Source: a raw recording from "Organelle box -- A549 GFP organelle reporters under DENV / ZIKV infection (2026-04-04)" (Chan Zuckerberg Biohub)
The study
Live A549 human lung adenocarcinoma cell lines, each carrying one GFP-tagged organelle marker, were imaged in 3D every 6 h on a spinning-disk confocal, either uninfected or infected with Dengue or Zika virus.

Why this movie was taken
It is one of 8 fields from the Dengue well (C2) of the NCLN line, part of a systematic collection and not chosen for what it shows; Zika (C3) and uninfected (C1) wells were filmed alike. Left panel: GFP-tagged NCLN, a marker for endoplasmic reticulum, as a maximum projection that may not span the cells' whole depth, shown with gamma 0.7 and fixed contrast; the brightest parts can saturate. Right panel: the same field in label-free phase, one plane. Scale 0.352 µm per pixel. There are only 5 frames, at 0, 6, 12, 18 and 24 h after the first; filming began a few hours after virus was added, dose not given. No channel reports which cells are infected. Cells can move, divide or detach unseen between frames. Bleaching, drift and focus are uncorrected. Fields of one well may overlap and are not independent replicates.

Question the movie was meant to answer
In a well given Dengue virus, do the ER reporter's brightness and distribution, and the cells' shape and number, change over 24 h, and if so in which cells?

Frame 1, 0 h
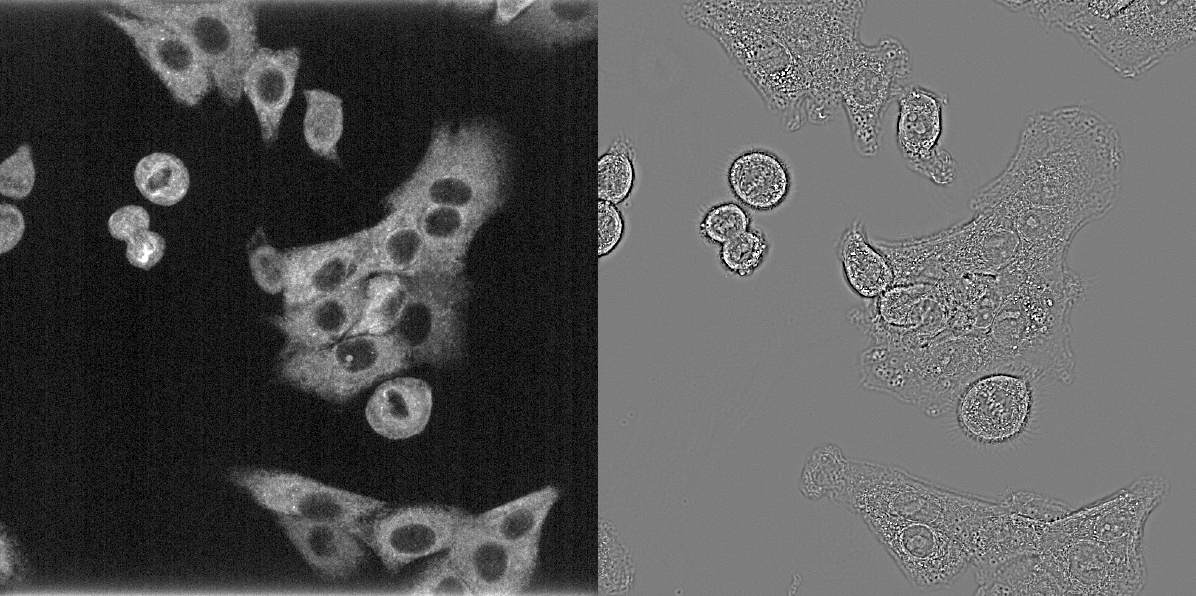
These A549 lung adenocarcinoma cells carry GFP on nicalin (NCLN), an ER membrane protein that, in other work, belongs to a complex at the Sec61 translocon that helps insert multi-pass membrane proteins. The ER is a continuous network running from the nuclear envelope to the cell periphery. Dengue depends on it: its polyprotein is made and threaded through ER membrane, and in other studies the virus remodels that membrane, often near the nucleus, into replication compartments. The experiment asks whether such remodelling, or cell loss, shows up in this reporter.

At this point most cells look healthy. They spread in cohesive islands with thin margins in phase, and NCLN fills their cytoplasm as a fine haze, excluded from smooth oval nuclei, with no consistent juxtanuclear clump. One nucleus has a bright spot over it, possibly an ER infolding or ER lying above it in the projection.

Two large round cells are probably in mitosis: ER surrounds an elongated central zone likely occupied by chromosomes, and fine fibres, probably retraction fibres, ring the one below the central island. The smaller joined pair may be daughters finishing division. Rounded cells look brighter partly because they are thicker, so brightness alone does not mark infection, and nothing here identifies infected cells.

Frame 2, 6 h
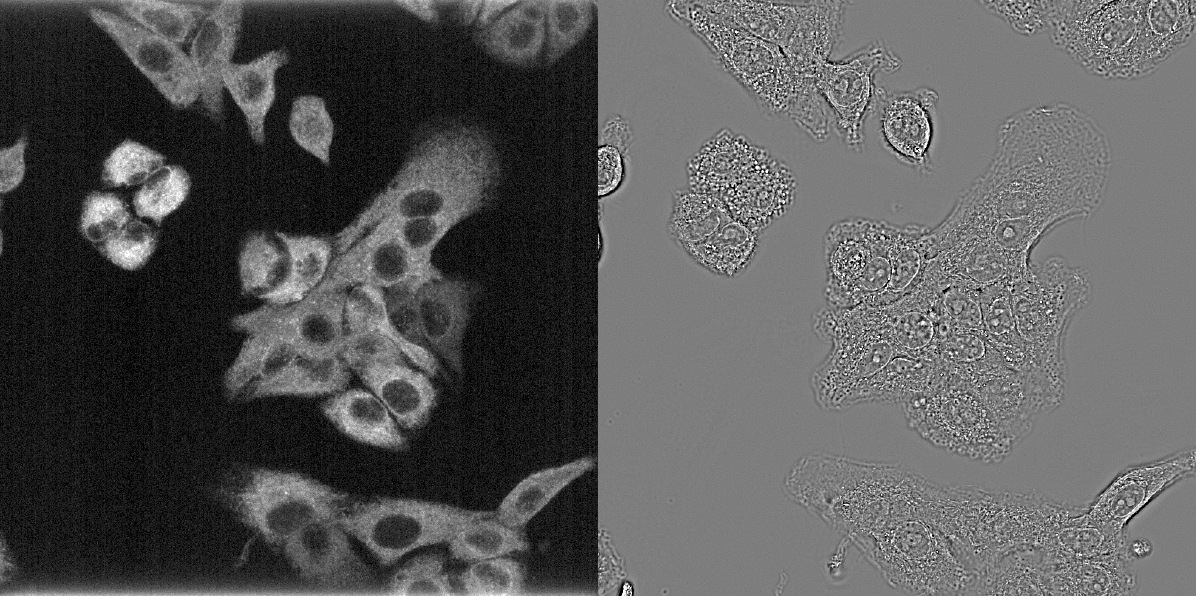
The dividing cells have completed mitosis, so part of the population is still cycling. The isolated round cell and the joined pair beside it are replaced by a cluster of four attached cells, and two adjoining interphase cells lie where the round cell below the central island was. Both changes fit division and respreading, supporting the mitotic reading, although cytokinesis fell between frames. Two compact cells also sit at the island's upper edge, from division or rearrangement; the outer one holds its ER as a rounded mass with a crescent nucleus pressed toward its neighbour.

The four-cell cluster now carries the strongest NCLN signal, with ER massed on each cell's outer side and the nucleus offset toward its neighbours. These cells have flattened in phase, covering about 960 µm² against 580 µm² for the round cells they replace, yet are slightly brighter on average, so rounding alone explains this less well than it did at 0 h. They may still be thicker than the island cells, or hold more reporter. Early infection is possible but untested, and some uninfected cells filmed alike also hold ER off-centre at this time, so the arrangement is not specific to Dengue. Elsewhere NCLN remains a diffuse haze around clear nuclei. The spot over one nucleus is no longer evident.

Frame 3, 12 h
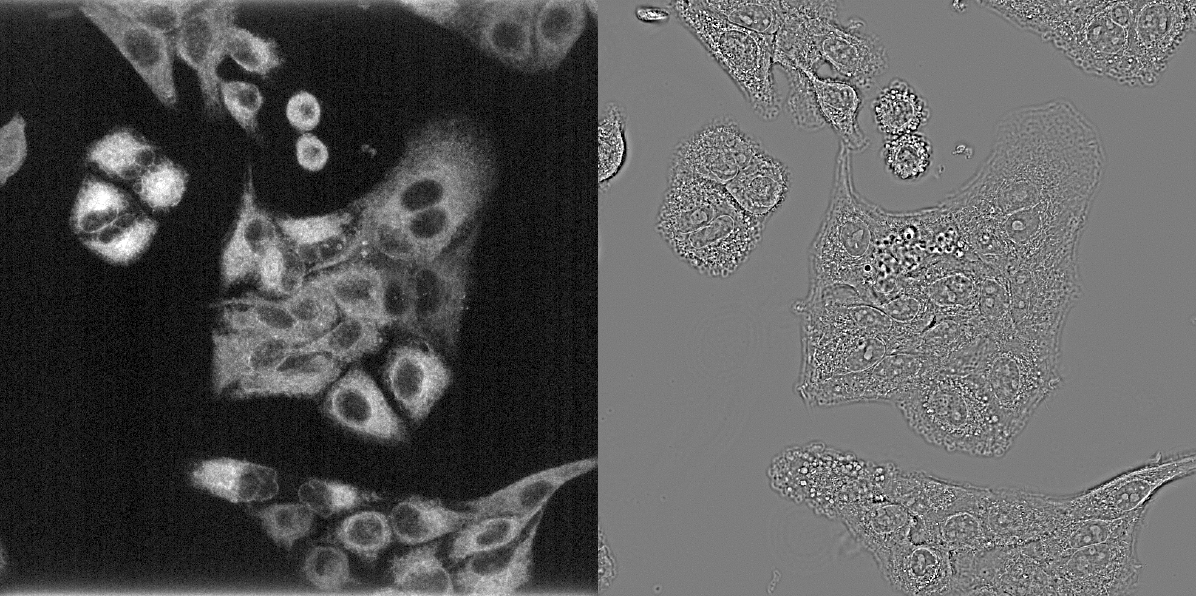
A subset of cells has reorganised its ER into dense masses beside the nucleus, while most of the central island keeps the diffuse NCLN haze. The brightest ER now covers about a tenth of the cell area, nearly twice its share 6 h ago, whereas it shrinks or stays small in uninfected fields filmed alike. In two lower-island cells the mass lies to one side and the lobed nucleus to the other, outlined by a thin NCLN rim. Their nuclei face each other, so they may be recent daughters. Cells at the central island's upper edge, where the compact pair sat, hold similar masses. The four-cell cluster has held the same polarity and brightness for 6 h, making a brief post-mitotic state less sufficient there. Dengue-driven compaction would fit, since in other work Dengue and Zika concentrate ER beside the nucleus (PMC10754076), but so would unusual cell shape or high expression.

The two cells below the central island also draw NCLN in around their nuclei, leaving ER-poor margins, since phase shows them still touching.

Division probably continues: two small round cells replace the isolated drop-shaped one, and the lower island holds more, smaller cells. Beside the ER-massed cells of the central island's upper edge, phase shows a new patch of large vesicles, mostly NCLN-poor, suggesting vacuoles, lipid or engulfed debris and possibly local stress.

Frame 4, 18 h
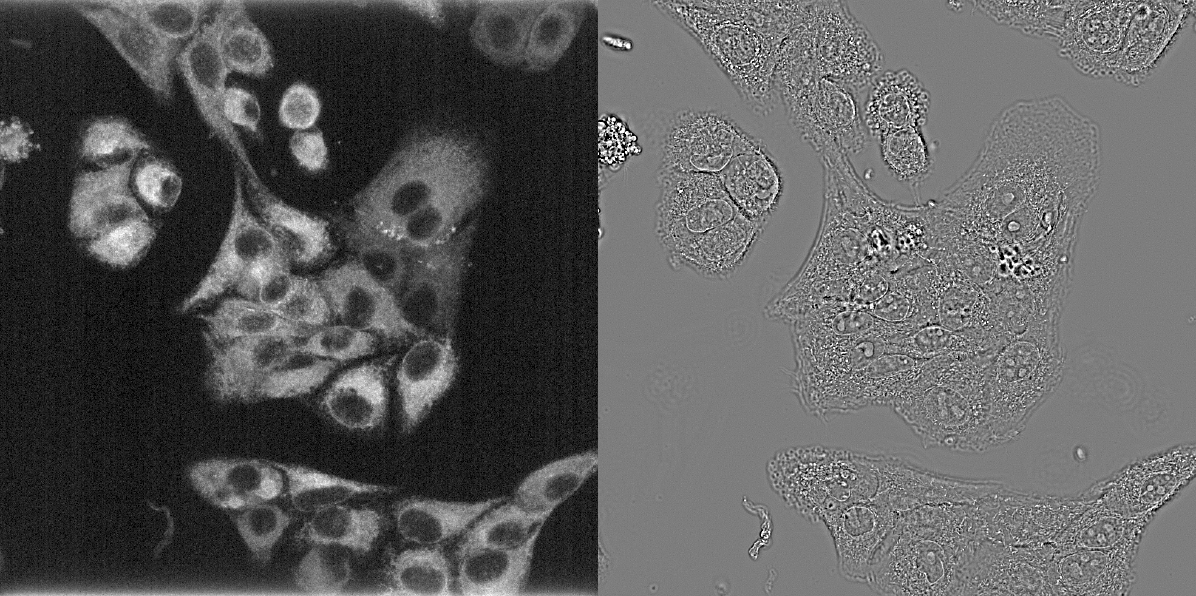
The ER masses prove changeable rather than steadily progressive. In the lower island's left-hand cell, NCLN now surrounds a rounder nucleus, leaving two compact bright patches beside it, while its neighbour has stretched out with its ER still to one side. The four-cell cluster has widened and dimmed by about 15% while island cells hardly changed, but the response differs between cells: one has spread its ER evenly, whereas the others still hold it in a mass with the nucleus to one side. Shape change or respreading can explain the loosening, without excluding compaction in the rest.

Other cells go the opposite way. Below the central island, one cell has gathered its ER into a cap against an indented nucleus and its neighbour has massed ER on one side of its nucleus. A cell at the central island's upper edge and a small one in the upper group also pack ER against a displaced nucleus. Dengue remodelling therefore remains possible in individual cells.

A cell at the field's left edge has probably died: its smooth body is replaced by a granular, blebbed cluster. Infection need not be the cause. The central island's vesicle patch has condensed, and another appears in the large flat cells near bright puncta, perhaps lysosomes or engulfed debris. The small pair is still mostly rounded after 6 h but covers more area, so slow respreading is under way.

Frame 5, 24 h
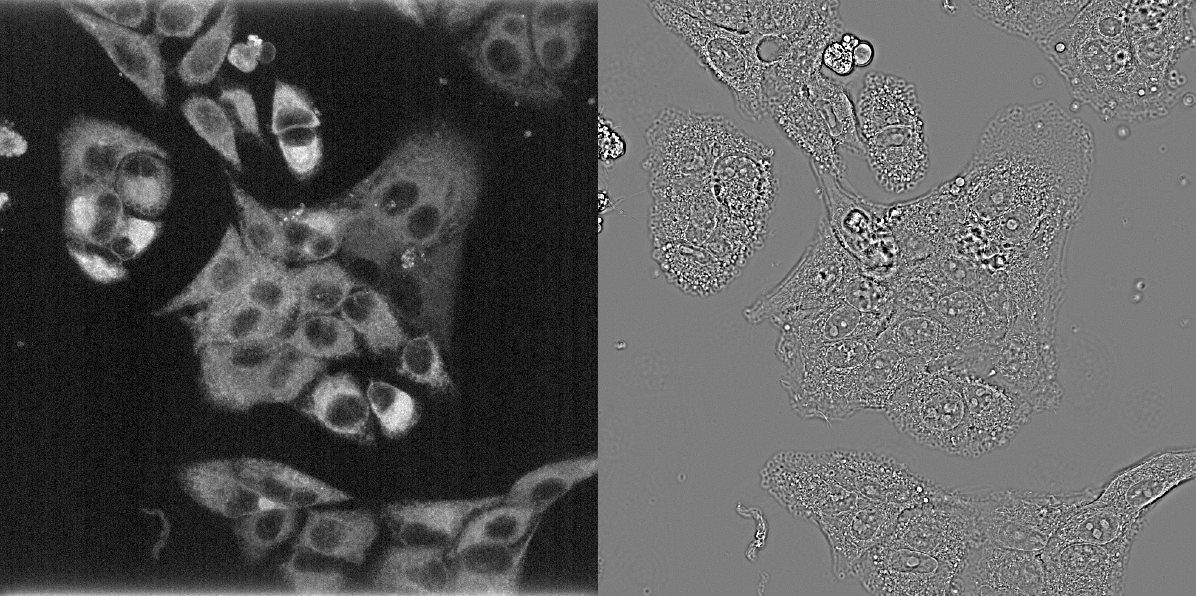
A minority of cells now pack their ER into sharply bounded masses beside displaced nuclei, while most of the central island keeps diffuse NCLN around central oval nuclei. The four-cell cluster now has at least five cell bodies, from division or arrival. Three hold dense, sharply bounded masses, the top one has spread its ER thinly, and a round one, with a two-lobed nucleus, lies within a smooth gap among its neighbours, possibly being engulfed. Individual cells thus gain and lose these masses, and the brightest ER covers less of the cell area than at 18 h. Phase shows most of these cells attached and flattened, making rounding an insufficient explanation for them.

The small pair has spread too, with nuclei facing across a shared border and ER massed at the outer ends, so delayed respreading after division is plausible. Below the central island there are now three cells: the left-hand one keeps its cap of ER, the right-hand one has drawn its ER into a thinner collar round its nucleus, and a small, intensely labelled cell with ER massed on one side lies between them, either a new daughter or an arrival. Phase shows wider, ER-poor cytoplasm around all three.

Dengue-induced remodelling could explain this patchiness, as could cell shape, stress or clonal expression. Such bright masses have almost gone from uninfected fields by this time, but those cells are also more crowded, so viral staining must decide. Another cell has probably died, leaving a blebbed NCLN-positive cluster beside the upper cells. Large refractile bodies appear in the central island, one of them coinciding with clustered NCLN puncta, as engulfed GFP-positive debris would look, yet most cells remain attached.

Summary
NCLN marks the ER, the membrane network where cells make membrane and secretory proteins and which, in other work, Dengue remodels to replicate. At 0 h most A549 cells held a diffuse ER haze around clear oval nuclei, and several round cells were probably dividing. By 6 h attached cells had replaced them, including a four-cell cluster with bright ER massed at its outer sides. At 12 h dense ER was most widespread, covering about a tenth of the cell area: lower-island cells and cells at the central island's upper edge packed ER beside displaced nuclei, and a vesicle patch appeared next to the latter. At 18 h some masses had loosened while others formed, so compaction was partly reversible, and a cell at the left edge had probably died. By 24 h sharply bounded ER persisted in some cells of the cluster, now at least five, in the newly spread small pair and below the central island, where a third cell had appeared. A second cell had probably died beside the upper group. Most central-island cells stayed attached with diffuse ER.

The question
Partly. ER distribution and apparent brightness changed in a minority of cells: the cluster (6–24 h, loosest in one cell at 18 h), the central island's upper edge (6–24 h), lower-island cells (12–18 h), the small pair (24 h), and the cells below the central island (12–24 h). Typical NCLN brightness fell about a fifth over 24 h, but uninfected fields dimmed as much, so this is probably bleaching. Early division and respreading changed shape and added cells (0–6 h), and two cells probably died (18 and 24 h); total number cannot be followed securely because cells crossed the field edges. In three uninfected fields, two overlapping, the brightest ER shrank from 4–5% of cell area to under 1%; here it rose from 3% to 10% at 12 h and was still 5% at 24 h. Cell coverage grew 1.3–1.8-fold there against 1.2-fold here. These differences fit an effect of Dengue, but each condition is one well, the uninfected cells were more crowded, and infected cells are unidentified.

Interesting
1. Neighbouring cells adopt mirror-image polarity, with nuclei facing each other and ER outward (lower-island pair at 12 h, small pair at 24 h). Some uninfected neighbours do so too, at 6–18 h, with less compact ER, so inherited or contact-driven polarity is likelier than infection as the cause of the symmetry. Frequent imaging for lineage, centrosome labelling and endpoint dsRNA or NS3 staining would test this.

2. NCLN leaves attached cytoplasm in the cells below the central island, which phase shows extending past the ER (12–24 h). The ER may retract, or NCLN alone may redistribute. In other work Zika and Dengue gather ER into perinuclear compartments, and for Zika this did not need microtubules (PMC10754076). I am moderately sure of the withdrawal. A second ER marker, viral staining and electron microscopy would separate these.

3. A vesicle patch appears at the central island's upper edge at 12 h and a second, separate one in the large flat cells by 18 h, with bright puncta nearby; at 24 h clustered puncta coincide with a refractile body. Another Dengue field shows a similar patch, the uninfected fields no obvious one. Engulfed GFP-positive debris, lysosomes degrading ER, or autofluorescence could explain them; confidence in any one is low. LAMP1 and lipid dyes, plus GFP-negative cells, would test these.

